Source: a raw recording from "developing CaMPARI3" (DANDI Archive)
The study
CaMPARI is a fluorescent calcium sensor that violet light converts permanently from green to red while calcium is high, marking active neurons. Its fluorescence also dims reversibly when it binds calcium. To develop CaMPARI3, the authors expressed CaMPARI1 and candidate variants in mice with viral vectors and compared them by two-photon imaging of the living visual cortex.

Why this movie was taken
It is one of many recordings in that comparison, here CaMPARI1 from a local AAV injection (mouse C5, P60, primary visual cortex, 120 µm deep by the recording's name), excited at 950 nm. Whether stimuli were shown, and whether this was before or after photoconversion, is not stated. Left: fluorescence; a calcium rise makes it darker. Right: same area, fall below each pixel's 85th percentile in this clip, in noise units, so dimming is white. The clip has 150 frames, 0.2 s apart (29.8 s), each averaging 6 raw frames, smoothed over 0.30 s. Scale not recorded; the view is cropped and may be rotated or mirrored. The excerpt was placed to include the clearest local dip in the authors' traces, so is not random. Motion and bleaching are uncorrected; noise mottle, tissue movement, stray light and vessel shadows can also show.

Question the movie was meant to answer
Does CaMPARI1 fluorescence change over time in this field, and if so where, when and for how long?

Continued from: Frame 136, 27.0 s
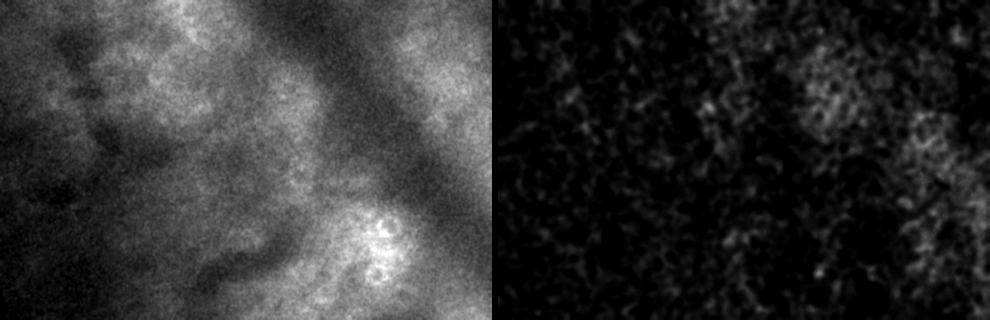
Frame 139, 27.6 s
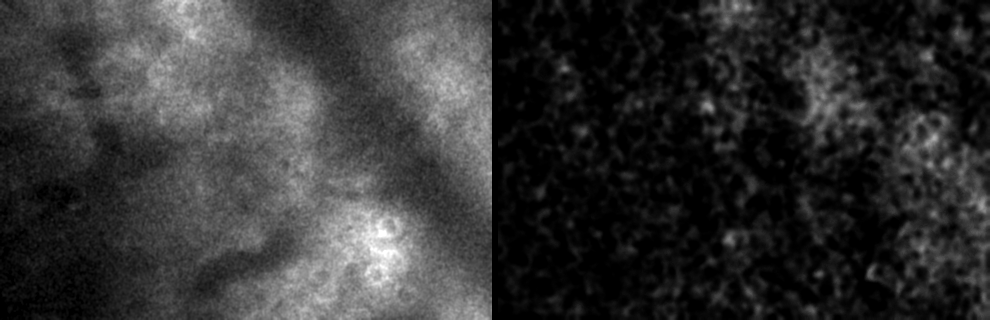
The neighbouring ringed cell changes, possibly taking in a little calcium. Its faint arc of CaMPARI1 deficit sharpens into a small crescent by 27.4 s and holds at 27.6 s, while its ring, still clear at 27.2 s, loses definition. Calcium entering the cytoplasm could dim the ring this way, but the loss is only a few percent and, as in its earlier ambiguous dips, comes while the tissue has drifted, so a change of optical section fits at least as well.

A faint ringed cell beside the smaller dark branch also dims by roughly 9% at 27.2 to 27.6 s. A brief calcium rise is possible, though the deficit covers only one side of the cell.

The neuron that dimmed three times probably remains near resting calcium. Its ring becomes clearer around a dark centre, with no compact deficit, so the softening at 27.0 s was not the start of a fourth episode. With one ring sharpening as the other blurs, uniform defocus is unlikely, though a tilt or local shift is not.

The large vessel's deficits persist and strengthen slightly. The rough ring at its far edge now encloses two gaps, which weakens any reading of it as one cell's cytoplasm.

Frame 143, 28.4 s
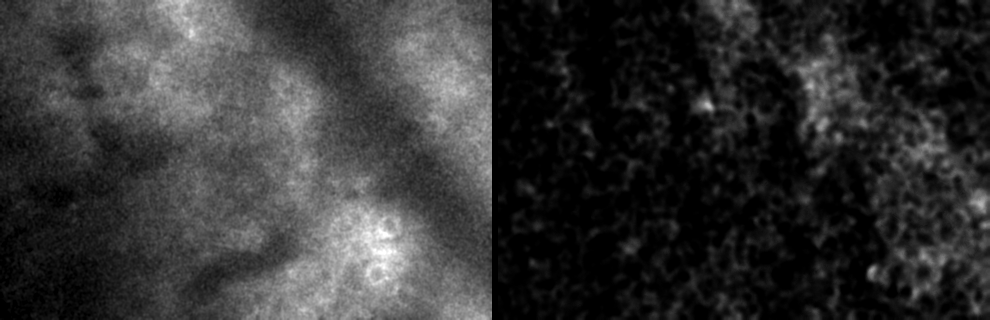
The neighbouring ringed cell keeps its small CaMPARI1 deficit, about 5% of its brightness, but a calcium rise now looks less likely. The crescent thickens into a compact spot by 28.0 to 28.4 s, still strongest on one side, while the cell's ring tightens around a clearer dark centre. The sensor-poor centre dims at least as much as the rim, so a changing optical section fits better than cytoplasmic calcium, although a modest local rise remains possible.

The neuron that dimmed three times probably stays near resting calcium for most of the interval. Its ring opens into bars by 28.4 s and has lost about 3% of its brightness against nearby tissue, with no compact deficit yet; this could be the first sign of a new calcium rise.

The rough ring of deficit at the large vessel's far edge breaks into irregular strands by 28.4 s, further weakening any reading of it as one cell's cytoplasm. A compact spot strengthens farther along the vessel, within its dark band, which favours tissue movement. The small spot in tissue away from the vessel, present since about 26.8 s, strengthens over its compact bright structure; it could be local calcium, but it outlines no ringed cell body. The deficit in the ringed cell beside the smaller branch fades.

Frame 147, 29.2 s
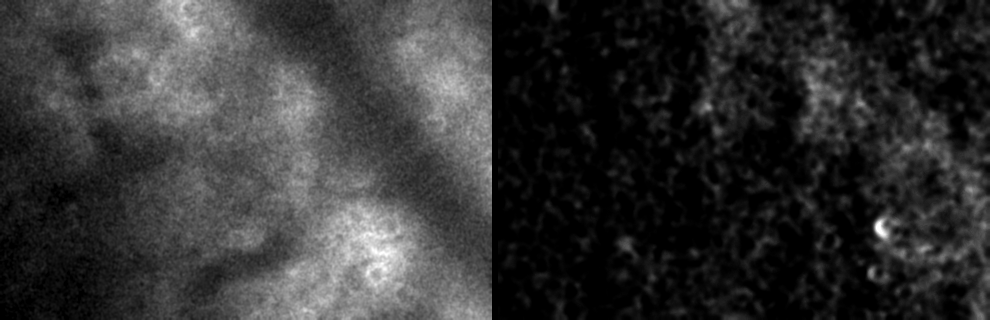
The neuron that dimmed three times probably begins a fourth calcium rise, after more than six quiet seconds. Its CaMPARI1 deficit is barely above the mottle at 28.6 s, forms a faint crescent at 28.8 s, then grows steeply through 29.0 and 29.2 s, still rising, as its fluorescent ring loses brightness and outline and is about 12% dimmer than nearby tissue would predict. A new burst of firing would let calcium enter faster than pumps remove it, and the crescent again curves around a spared centre, as in cytoplasmic dimming. It is strongest on the same flank as before, the brightest part of the resting ring.

The neighbouring ringed cell stays distinct. Its compact spot thins into a weak partial ring by 28.8 s and fades slightly as the first cell dims, so a shared shift poorly explains the new dip. Its own calcium rise remains unproven.

The large vessel's deficits soften, with the compact spot in its band fading, and the tissue spot away from it also weakens. These separate time courses support renewed activity in one neuron.

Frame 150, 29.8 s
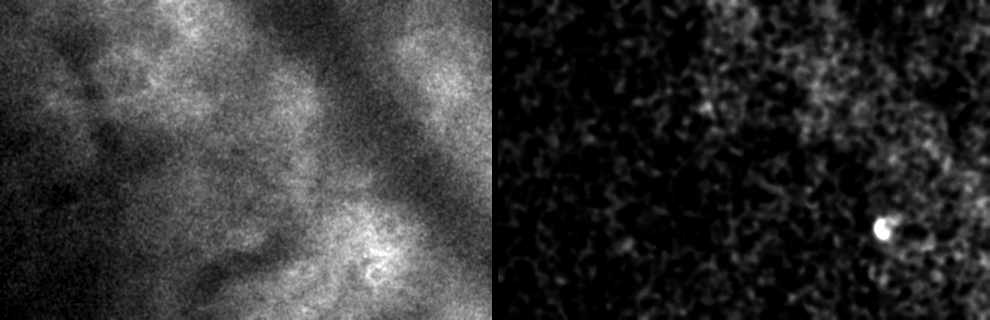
The neuron that dimmed three times drives its fourth calcium rise to the highest level of the clip and is still there when the clip ends. Its CaMPARI1 deficit thickens rapidly through 29.4 and 29.6 s, and the ring ends about 18% dimmer against nearby tissue, with a fainter arm curving partway around the spared centre. The fluorescence itself is still falling at 29.8 s, but more slowly, so calcium entry may be nearing balance with extrusion, though temporal smoothing could mimic this levelling. Dimming is still strongest on the flank that is brightest at rest.

The neighbouring ringed cell's weak deficit fades as this one strengthens, without disappearing, which argues against a shared shift. Its fluorescent ring becomes open and irregular, as a slight change of optical section could produce. The large vessel's deficits stay diffuse.

CaMPARI1 fluorescence therefore does change here, most convincingly in one neuron: three recovered or partly recovered episodes of about four to six and a half seconds, the first two running together, and a fourth cut off. Repeated firing is the likely cause, but was not recorded directly.

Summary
Neurons in upper visual cortex express CaMPARI1, which dims while it is bound to calcium and brightens as calcium is cleared. Ring-shaped cell bodies suggest sensor in the cytoplasm around a sensor-poor nucleus. One ringed neuron dimmed repeatedly. The first episode began around 2.4 to 2.6 s, plateaued from 5.6 to 7.0 s and was only about half cleared at 8.0 s. A second began near 8.4 s, peaked around 9.4 to 9.8 s and had mostly gone by 12 s. After about three and a half quiet seconds a third ran from about 15.4 to 22.0 s, partly recovering and strengthening again on the way. A fourth began near 28.4 s and was still strong at the end. At their peaks the ring was about 12 to 18% dimmer than nearby tissue would predict. Bursts of firing probably admitted calcium, then extrusion and slow release from the sensor restored brightness. The neighbouring ringed cell showed only weak dips of about 6%. The dark band of the large vessel brightened and dimmed with slow tissue drift, more like movement than neuronal calcium.

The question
The movie answers partly. Fluorescence does change, most convincingly in one neuron in the brightest cluster, with three episodes of about four to six and a half seconds, the first two running together, and a fourth cut off after at least one. The 11.0, 16.8 and 29.8 s frames show its compact deficit and lost ring; at 25.2 s the ring is back and the deficit gone. Sideways movement does not explain it: the tissue drifts by less than a tenth of a cell's width, which would change the ring by under 1%. The whole ring dims, most on the flank brightest at rest, without any edge brightening. A purely local change in depth is not ruled out. Calcium is the likely cause but is unproven. Weaker changes in the neighbour, in a cell beside the smaller branch around 27 s, in neuropil and over the vessel remain unresolved.

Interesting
1. The neuron's dimming halved in roughly 1 to 1.6 s after each completed episode, whereas its rises varied from under a second to several seconds. Purified CaMPARI1 releases calcium with a half-time near 2.4 s (PMC6202339), so the sensor may set the recovery while firing sets the rise. Confidence is moderate for the timing, low for its cause. Simultaneous electrical recording from the cell would test it.

2. Two nearby neurons behaved differently. The neighbour's small dips included its sensor-poor centre and partly followed tissue drift, so they may be changes of optical section; a weak calcium response is also possible. Confidence is moderate that the time courses differ, low on why. Presenting known visual stimuli, with a second, calcium-insensitive fluorophore to correct for movement, would help.

3. The large vessel's band was brightest around 6 to 9 s and 19 to 22 s and darkest around 2, 15 and after 26 s, closely following the tissue's sideways drift, while its edges stayed in place. Spontaneous vasomotion near 0.1 Hz is known, and dilation darkens a vessel's shadow (PMC11023696), but steady edges do not support it here. Head-fixed mice can show depth shifts of several micrometres (PMC7318612), which seems likelier, with low confidence; neuropil activity accompanying movement is also possible. Labelling the plasma and tracking depth would separate these.

